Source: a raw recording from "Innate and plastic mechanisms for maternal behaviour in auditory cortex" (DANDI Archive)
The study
Mouse pups away from the nest emit ultrasonic distress calls, and virgin females can learn to retrieve them while co-housed with a mother and litter. The authors imaged calcium in excitatory or inhibitory auditory cortex neurons of female mice during tones, pup calls and tempo-morphed calls, to ask how much call sensitivity is innate and how pup experience and oxytocin shape it.

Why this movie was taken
NV63, a C57BL/6 virgin, was co-housed while slowed pup calls were played, tested for retrieval every 12 h, and imaged 24 h after first retrieving. Calls with changed inter-syllable intervals were played during imaging (the session name suggests morphs of prototypical call 61f); sound times are not stored. In vivo two-photon, one grey panel: a calcium indicator (not named in the metadata) in excitatory neurons, brighter as calcium rises with firing. Raw rate 3.9 frames/s; the clip runs 0 to 59.14 s, from raw frames 195-428 of 1620. A 3-frame (0.8 s) running mean and slight smoothing blur fast events. Fixed contrast, gamma 0.85; no motion or bleaching correction. Scale not recorded; picture may be rotated or mirrored. The excerpt was not chosen for its content.

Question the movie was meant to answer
Do excitatory neurons in this field change brightness while tempo-morphed calls are played, and if so which ones and when?

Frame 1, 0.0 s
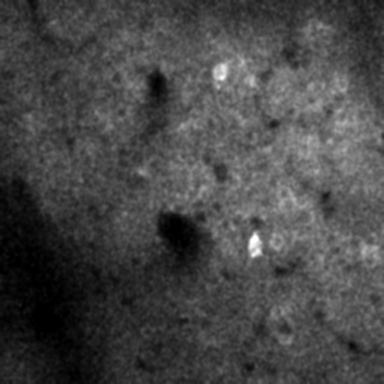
Excitatory neurons of the auditory cortex are being filmed here in a virgin female that has recently begun retrieving pups. Sound reaches these cells mainly through thalamic and local cortical synapses, while inhibitory neurons limit when they fire. Each spike opens voltage-gated calcium channels, and the indicator brightens as calcium enters, then dims over roughly a second as pumps clear it. The experiment asks which cells respond when the gaps between call syllables are altered, after an animal has learned with slowed calls.

At this moment most neurons look quiet or only weakly active. Several somata, including the one beside the brightest cell, are faint rings, as expected when the indicator fills cytoplasm and is kept out of the nucleus. Between them lies a hazy neuropil of dendrites and axons. The dark gaps are probably blood vessels, either crossing this plane or shadowing it from above.

Two cells stand out. The brightest, a tapered soma, could be firing strongly, but its signal fills most of the body, so it may instead be overloaded with indicator or unhealthy. The other, rounder cell is less intense. One frame cannot separate high calcium from high expression; a rise and decay would point to firing, steady brightness would not.

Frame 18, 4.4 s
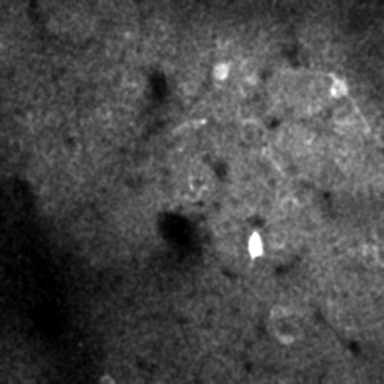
The tapered neuron is firing in bouts, so its brightness reflects calcium changes. Between about 1.5 and 2.0 s it fades to a faint ring and stays dim at 2.8 s, then by 3.6 s it is brighter than at the start and still saturated at 4.4 s. The neighbouring ring cell and vessels hold their places, so a focus shift is unlikely. This corrects my earlier worry about overload: at rest its nucleus excludes the indicator, as in a healthy cell.

Other neurons fire briefly and at different times. A cell near the upper vessel lights up at 2.8 s with a thin process, and is lost in the background by 4.4 s, when another lights up at the opposite side with two processes. Probably back-propagating spikes open calcium channels along these dendrites. Such sparse, staggered firing is typical of cortical excitatory cells; without sound times, it could be call-evoked or spontaneous. The rounder cell stays bright throughout, so its state remains unclear.

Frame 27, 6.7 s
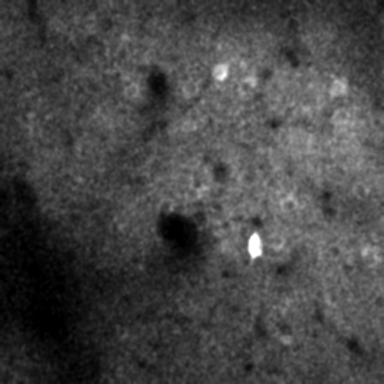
The neuron that was lighting up with two processes completes a calcium transient here. Its soma and dendrites brighten further by 4.6 s and stay strong at 5.1 s. By 5.6 s the dendrites have largely faded while the soma remains a bright ring, and by 6.7 s the soma is dim too. Thin dendrites probably clear calcium faster because they have more membrane, and so more pumps, per unit volume, though a weak dendritic signal also drops into the background sooner. This looks like a short burst followed by clearance.

As it fades, the small ring-shaped cell beside the upper vessel fires again. It is the same soma that lit up with a thin process near 3 s; it had not quite returned to rest when it brightened from 5.6 to 6.1 s, and it is nearly lost by 6.7 s. Two bursts about three seconds apart could follow two sounds or an intrinsic rhythm. The large ring cell below the tapered neuron dims over the same interval. The somata are still staggered.

The tapered neuron stays saturated, suggesting continued spiking, although saturation would hide a partial decay. The rounder cell remains steadily bright, which favours high baseline indicator or calcium over separate bursts.

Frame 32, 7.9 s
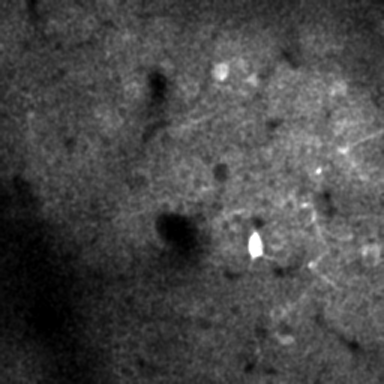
Thin, branching dendrites light up together along one side of the field, most likely because calcium has entered an active arbor whose cell body lies outside this plane. At 7.4 s several bright points and faint segments emerge at once, and by 7.9 s they form kinked, branching processes extending well beyond the tapered neuron. Bright spots are probably branch points or places where dendrites cross the plane. Back-propagating spikes or a dendritic calcium spike could recruit branches this widely, but the running mean hides any direction of spread, and one or several neurons may contribute.

Refocusing is an unlikely cause. The surrounding vessels and cell outlines keep their pattern as the dendrites appear, changing no more than in the quiet seconds before, and the segments rise and peak together, as expected when spikes load one arbor with calcium.

The tapered neuron stays saturated, and the fine process at its base, also visible near 4 s, shows again. Most somata do not brighten with the dendrites, so the event belongs to one or a few cells rather than to the whole field.

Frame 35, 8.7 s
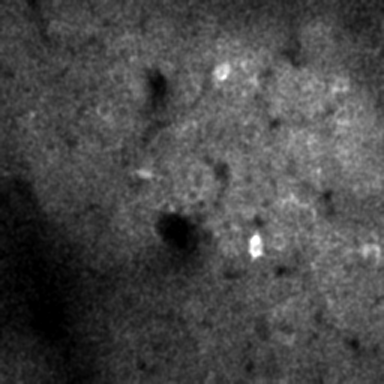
The dendritic arbor's calcium signal is ending. Its thin segments fade from 8.2 s and most are lost by 8.4 s, while the brightest spot persists to 8.4 s and is faint by 8.7 s. Pumps clearing calcium after a brief burst would produce this decay. Vessels and cell outlines hold their pattern meanwhile, so clearance explains the fade better than tissue leaving focus. The whole event lasts little more than a second, some of that added by the running mean.

The tapered neuron stays saturated until 8.2 s, begins to shrink at 8.4 s, and by 8.7 s shows a dimmer core, probably its nucleus. Its calcium is therefore likely falling as spiking slows or pauses. The rounder neuron now looks like a ring, so it too excludes indicator from its nucleus.

A small elongated structure above the large vessel appears at 8.4 s and strengthens by 8.7 s, perhaps part of another neuron starting to fire. Activity remains staggered.

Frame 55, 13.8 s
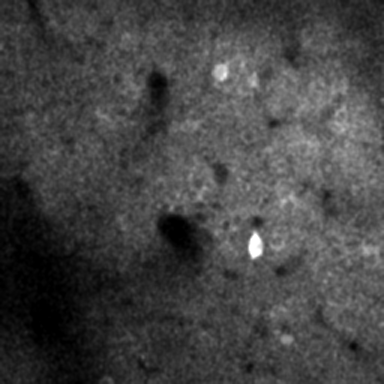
The tapered neuron has resumed firing after only a brief dip. Its dim core is gone by 9.5 s and the soma is saturated again, with only a small greyer patch at 12.0 to 13.8 s. Its calcium therefore stays high for seconds, probably because new spikes arrive before pumps clear the last load. Calls or intrinsic bursting could drive this.

One branch of the dendritic arbor becomes active again, alone. The bright point nearest the tapered neuron's level, with its trailing segment, returns at 10.2 s and is as strong at 10.8 s as in the whole-arbor event; it fades by 12.0 s and reappears more weakly at 13.1 s. The arbor's other points, including the one that faded last at 8.7 s, stay dark. Such selectivity suggests a local dendritic spike in one branch, or that the earlier arbor combined several neurons, of which only one has fired again.

The small ring cell beside the upper vessel also fires a third, weaker burst near 10.0 s. A small cell in the lower field brightens along one edge from 9.5 s and remains visible, through modest activity or a changed plane. The elongated structure above the large vessel fades by 9.5 s, so it was brief. Most somata stay quiet.

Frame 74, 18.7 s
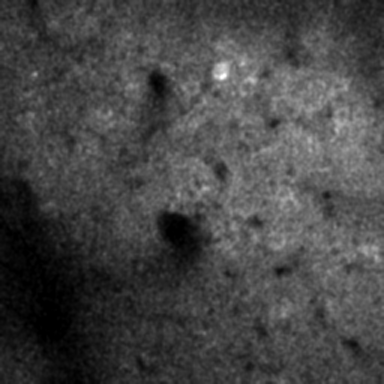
The tapered neuron's long firing bout ends here, and its calcium is cleared over about four seconds. Its soma is still near saturation at 14.6 s, shows grey patches by 15.4 s, is clearly dimmer with a darker core at 16.4 to 17.2 s, is only a faint outline at 17.9 s and merges with the neuropil by 18.7 s. The adjacent ring cell stays visible until 17.9 s while this neuron fades, so clearance rather than lost focus explains most of the decline. At 18.7 s that ring also blurs, so a small plane change may hide the last trace.

This is slower than the clearance of about a second I described at the start. Spiking probably tapered off rather than stopping at once, or a heavy calcium load slowed recovery; display saturation hides when the fall began.

The small cell in the lower field also loses its filled look by 15.4 s and is a faint ring at 17.2 s, through falling calcium or a shifted plane. The rounder neuron stays bright, and no other soma fires comparably, leaving the field quiet.

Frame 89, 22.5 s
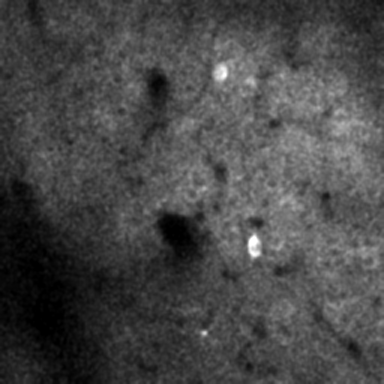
The tapered neuron fires again after about a second of near silence. Its soma climbs from lost in the neuropil at 18.7 s to saturated by 19.5 s, a rise much faster than its previous fall, as expected when a burst of spikes opens calcium channels together. It holds until 20.5 s, drops to a grey, still visible body at 21.2 to 22.0 s, and is bright again by 22.5 s, with a grey patch probably marking its nucleus. A second burst apparently arrived before the first load was cleared. The drop takes under a second, so clearance in this cell can be quick; this favours tapering spikes as the cause of its earlier four-second fade.

The adjacent ring cell stays dim, so the two neighbours are not recruited together. A small bright spot appears in the lower field at 22.5 s, perhaps a dendrite crossing the plane. Repeated bursts in one cell could follow successive calls or arise intrinsically; without sound times, neither can be chosen.

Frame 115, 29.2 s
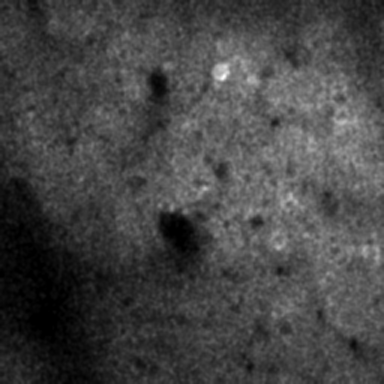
The tapered neuron's run of bursts winds down, ending in a quiet state. It is still saturated at 23.6 s, falls to a faint grey body by 24.8 s, and brightens again by 25.9 s, though less than before. This weaker peak probably reflects fewer spikes, as would occur if its synaptic drive were waning or its excitability were reduced by calcium-activated potassium channels after repeated firing. By 26.9 s the lower soma has greyed, at 28.2 s only a dim ring remains, and by 29.2 s the cell merges with the neuropil as calcium is cleared.

The adjacent ring cell remains visible at 29.2 s, so wholesale loss of focus is unlikely. It looks clearest at 24.8 and 29.2 s, when the tapered cell is dim, but a small plane shift could explain this as easily as opposing activity.

The small spot in the lower field fades by 23.6 s and is gone by 24.8 s. The rounder neuron stays bright, and no other soma shows a comparable transient.

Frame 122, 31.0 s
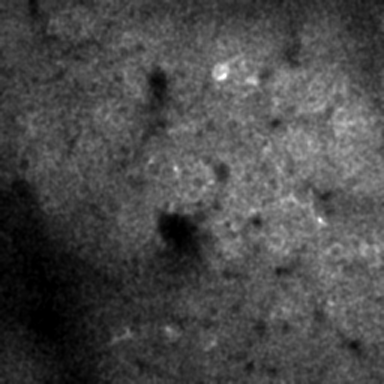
Calcium rises broadly across the field here while the tapered neuron stays silent. From 30.7 s the hazy neuropil brightens, reaching about 6% above its usual level by 31.0 to 31.2 s over a large part of the tissue. Neuropil signal sums many fine dendrites and axons, and in visual cortex it varies coherently over hundreds of micrometres, probably through shared input [PMC5519560]. A shared volley of input, from sound, arousal or spontaneous network activity, would fit.

Within it, single dendrites stand out. A spot appears at 30.7 s in the region of the earlier arbor and is stronger by 31.0 s with a segment trailing from it. By then two points above the large vessel and three short processes in the lower field are also visible; one of these is the kinked process that was lit near 2 s. Back-propagating spikes or local dendritic spikes could load them, and their spacing suggests several neurons.

Vessels and cell outlines keep their pattern through the onset, and the ring cell beside the tapered neuron hardly changes, so neither refocusing nor a change in illumination explains the rise well. The small body beside the rounder neuron also brightens from 30.5 s. No soma shows a clear burst, so the shared signal is mainly in processes.

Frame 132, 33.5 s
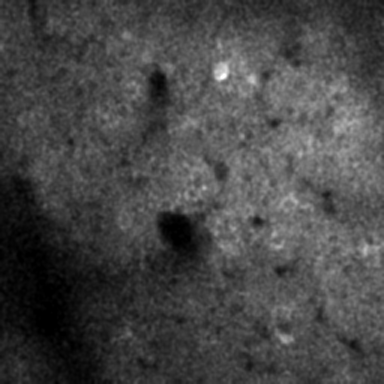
The broad calcium rise has ended, leaving a few fading dendrites, and the tapered neuron stays silent. Neuropil brightness is back at its usual level by 31.7 s, well under a second after its peak. The bright spot near the earlier arbor is only a blurred patch by 31.5 s and is lost by 32.3 s, while the kinked process in the lower field fades more gradually, probably because its calcium load was larger or a few spikes followed.

Two different short processes appear at 32.8 to 33.0 s, one ending in a bright point, and are gone by 33.5 s. The tissue shifts in depth over the same interval, with the vessels and cell outlines changing near 32 s and again by 33.5 s. These two processes may therefore have been carried through the focal plane rather than loaded with calcium, and their parent cells cannot be identified.

A small lower-field cell brightens along one edge by 33.5 s, possibly the one seen from 9.5 s. It may be starting to fire or entering focus. The rounder neuron changes from a ring to a filled body, probably because the plane moved.

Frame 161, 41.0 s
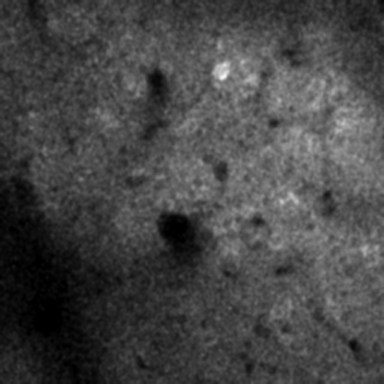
The excitatory population stays almost silent here: no soma shows a clear burst, and the tapered neuron has now been quiet for about 12 s, far longer than its earlier pauses. The rounder neuron remains bright, so a general loss of signal is unlikely. The tapered cell's synaptic drive has probably fallen, or inhibition or slow potassium currents are keeping it below threshold. This could be a gap between calls or calls that fail to drive these cells.

The small lower-field cell keeps its bright edge at 34.8 s, is fainter by 36.1 s and is nearly lost by 37.4 s. After 35 s the vessels and neighbouring cells hold their pattern, so calcium clearance over two to three seconds explains most of this, though a depth shift up to 34 s may have started it. A ring-shaped soma near the field's edge stands out at 37.4 s and gives way to a short bright segment at 38.4 s. These changes barely exceed the background grain, so they are weak evidence for firing.

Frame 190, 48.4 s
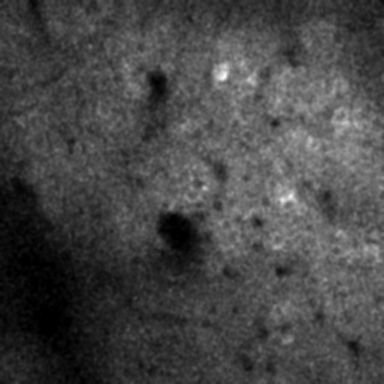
Brief, scattered calcium signals return here in several different neurons. A small ring-shaped cell beside the upper vessel brightens at 42.2 s and is nearly lost by 43.5 s, a short burst followed by clearance. It lies on the opposite side of the vessel from the cell that fired in the first ten seconds, so it is another neuron.

An irregular soma lying between the tapered neuron and the field's edge brightens near 46.6 s, dims by 47.1 s, and is brightening again at 48.4 s. Its calcium therefore rises twice within about two seconds. The tapered neuron, at its own place nearby, stays at its resting level.

Between these two events a spot with a trailing segment and a separate curved process farther out light up together from 46.9 s, peak near 47.4 s and are lost by 48.4 s. The same two appeared together, more faintly, at 30.7 s. Repeated matched timing suggests branches of one neuron whose soma is out of view, carrying the same spikes. The vessels look much the same as at 45.8 s, so calcium entry explains their onset better than refocusing.

The small lower-field cell again shows a bright edge from about 45.8 s, and the rounder neuron stays bright. The staggered timing gives no evidence of a shared call response.

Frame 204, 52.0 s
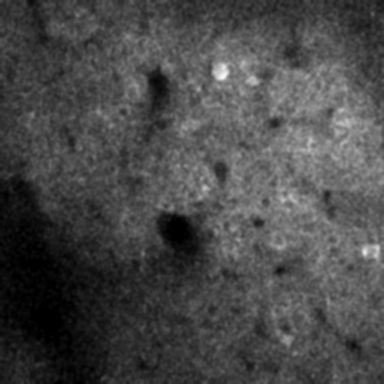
The irregular soma's second calcium rise ends, and later a broader signal begins to build. That neuron stays bright to 48.9 s, falls to a faint ring by 49.7 s and is back near rest soon after, a quick decline that fits a few spikes followed by clearance. The tapered neuron remains silent throughout.

Activity moves to other cells. A small body at the lower edge appears around 50.2 to 50.7 s and is gone by 51.7 s; a cell in the same place lit up near 4.9 s, so this is probably a repeated transient, though it could be tissue moving into view. A soma at another edge of the field stays faint to 51.5 s, then brightens abruptly and is a clear bright ring at 52.0 s, so it is probably firing, with the indicator excluded from its nucleus.

The hazy neuropil also brightens, by about 4% at 51.2 s and 5% at 52.0 s. More of the fine dendrites and axons across the field are therefore probably taking up calcium, as near 31 s. A thin process near the rounder neuron shows at 50.2 and 51.5 s but not steadily; it may be that cell's dendrite drifting through focus.

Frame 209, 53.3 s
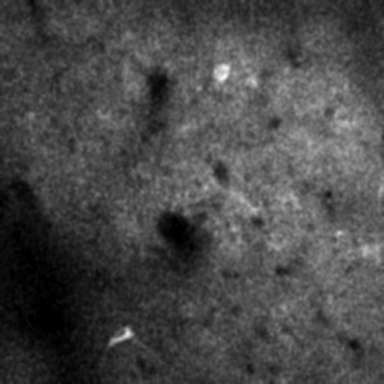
The broad calcium rise reaches its peak here, the largest of the clip. Neuropil brightness climbs to nearly 9% above its usual level at 52.5 s, in up to about half of the tissue, and has mostly fallen by 53.3 s. Several cells brighten with it: the soma at the field's edge most, and more weakly the small cell beside the upper vessel. The tapered neuron and its neighbouring ring cell do not join, so a change in illumination is unlikely. A volley of shared input, perhaps call-evoked or tied to arousal, could produce this.

Two dendrites stand out. One thin process, running from the small central vessel past the large one, emerges at 52.5 s, is clearest at 52.7 to 53.0 s and is fading by 53.3 s. The kinked process near the lower edge, already active near 2 and 31 s, is barely visible at 52.5 s and keeps brightening to 53.3 s. Back-propagating spikes or local dendritic spikes could load both, and their different time courses suggest two neurons.

The edge soma holds its bright ring to 52.5 s, dims at 52.7 s and is nearly lost by 53.3 s. The small lower-field cell fades with it as the tissue shifts in depth, so movement probably hid part of both and may have helped expose the dendrites.

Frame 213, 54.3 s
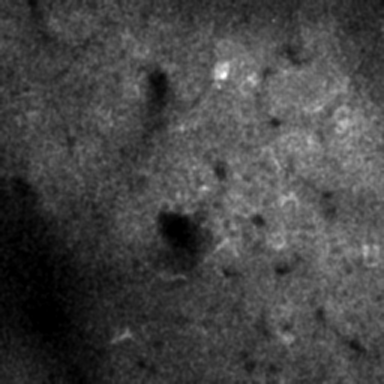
The broad calcium rise is over, and the two dendritic signals from the last note end with it. Neuropil brightness returns to its usual level by 53.5 s and is slightly below it at 54.3 s, as calcium is cleared from many fine processes. The process beside the large vessel is mostly lost by 53.5 s. The kinked one near the lower edge holds to 53.5 s, dims by 53.8 s and is a faint remnant at 54.3 s, with its later end again suggesting a separate neuron. No soma starts a clear burst.

The tissue also shifts in depth. From 53.8 s several ring-shaped somata sharpen together, the small lower-field cell returns, and by 54.3 s the edge cell shows as a dim ring. Refocusing probably explains most of this, while loss of the surrounding haze would also make resting somata stand out. The same shift may hasten the kinked dendrite's fade.

A thin curved process below the large vessel appears at 54.0 s, and a branched one beside it strengthens by 54.3 s. These could carry new calcium signals or be newly in focus. The rounder neuron stays bright.

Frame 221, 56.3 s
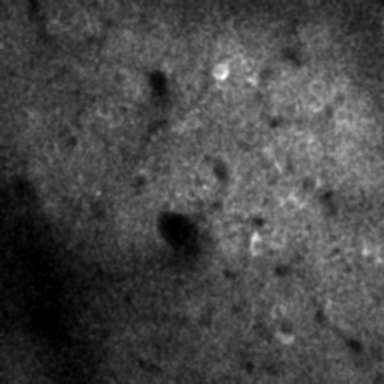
Two dendritic segments complete a brief calcium event together, and then the tapered neuron starts to fire again. The spot with a trailing segment and the curved process farther out, the same pair that lit up near 47.4 s, both brighten at 55.3 s, peak near 55.6 to 55.8 s, weaken by 56.1 s and are faint by 56.3 s. Repeated rise and fall in step makes it likely that they are branches of one neuron carrying the same spikes, though two neurons sharing input could look alike. Faint traces of both were present at 54.3 s and the surrounding cells hold their pattern during the event, so calcium entry explains the rise better than refocusing.

A tapered soma with a dark core, at the place of the once-dominant neuron, brightens weakly at 55.0 to 55.3 s and clearly by 56.3 s, its first definite activity since 29 s. The neighbouring ring cell shows no matching rise, so this is probably renewed firing. It follows the dendrites by about half a second, so they need not belong to it. The processes near the large vessel vanish by 55.0 s, which leaves their activity unproven.

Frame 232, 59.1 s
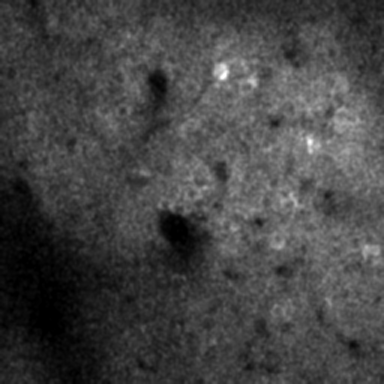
The tapered neuron's renewed firing proves brief. Its soma is still bright at 56.8 s but is nearly lost in the neuropil by 57.3 s and stays silent to the end, so a few spikes probably let in calcium that was mostly cleared within a second. The peak falls well short of the saturated bursts of the first half minute. The adjacent ring cell stays visible, which argues against wholesale focus loss, although the small lower-field cell fades at the same step and a slight depth shift may have dimmed both.

The cell at the field's edge gains a ring outline by 57.9 s and then holds it, more like a change of plane than a burst.

At 59.1 s a bright spot with a short extension appears abruptly near the earlier arbor, while nearby vessels look similar to 58.6 s. This favours new calcium entry in a dendrite, but its decay falls outside the clip. The minute ends with sparse, staggered activity; without sound times, no event can be assigned to a call.

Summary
Excitatory auditory cortex neurons integrate thalamic and local synaptic input under inhibitory control. When they spike, calcium enters through voltage-gated channels and brightens the indicator, and pumps then clear it. Over this minute somata fired sparsely and mostly out of step, against a neuropil that twice brightened broadly.

One tapered neuron dominated the first half. It paused near 2 s, stayed bright from 3.6 to about 14.6 s with a brief dip near 8.7 s, and faded by 18.7 s. It burst again at 19.5 and 22.5 s, peaked more weakly near 25.6 s and was quiet by 29.2 s. Only one short event followed, near 56.6 s. Its neighbouring ring cell never clearly joined it.

Other somata fired briefly: a cell beside the upper vessel at 3.1, 6.1 and 10.0 s, a soma with two dendrites peaking near 4.9 s, a different cell across that vessel at 42.2 s, an irregular soma at 46.6 and 48.6 s, and probably an edge cell at 52.2 s. Dendrites brightened at 7.9, 10.8, 31.2, 47.4, 53 and 55.6 s, probably through back-propagating or local dendritic spikes. Depth shifts near 23, 32 to 33.5 and 52.7 to 54.3 s may have exposed others. The rounder neuron stayed bright, probably from high baseline calcium or expression.

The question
The movie answers this partly. Some excitatory neurons do change brightness: the tapered neuron most clearly (saturated at 4.4 s, a faint ring at 28.2 s, at rest by 31.0 s), the soma with two dendrites (4.4 to 6.7 s), the two cells beside the upper vessel, and the irregular soma. The edge cell's rise at 52.0 s is less certain, because a depth shift accompanied its loss. Most somata show no clear transient. The neuropil brightens broadly at 31.2 s (about 6%) and 52.5 s (nearly 9%), with several dendrites and, at 52.5 s, a few somata; these are the only candidates for a shared response.

Whether calls drove any event cannot be answered: sound times are missing, and one minute without a silent comparison cannot separate evoked from spontaneous firing. A co-housed virgin that had not yet retrieved shows neuropil swings of similar peak size while tempo-changed calls are played, so they cannot be taken as a mark of learning. Nor can this clip show tuning to call tempo.

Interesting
1. The tapered neuron switches from prolonged bursting to near silence after 29 s. This could reflect adaptation to repeated sound, a change in arousal, or intrinsic bursting. I am confident of the switch, but not of its cause. Aligning the full recording with sound times and pupil size would test this, and cell-attached recording would count its spikes.

2. Two separate dendritic segments light up together at 47.4 and 55.6 s, and faintly at 30.7 s, without a visible active soma, whereas one branch of the arbor seen at 7.9 s fires alone and at full strength at 10.8 s. The pair is probably one out-of-plane neuron; the lone branch could be a local dendritic spike or a second neuron. I am fairly sure calcium rose in both cases, because surrounding cells kept their pattern. Fast multi-plane imaging with a static red marker would trace the parent cells and correct for depth shifts.

3. The neuropil rises at 31.2 and 52.5 s could be a volley of shared input, perhaps from a call, or a change of brain state; in visual cortex neuropil signals vary coherently over hundreds of micrometres and depend on brain state [PMC5519560]. I am fairly sure of the rise at 31.2 s; tissue movement may add to the one at 52.5 s. Sound times, pupil and movement records, with a calcium-independent marker, would separate these.

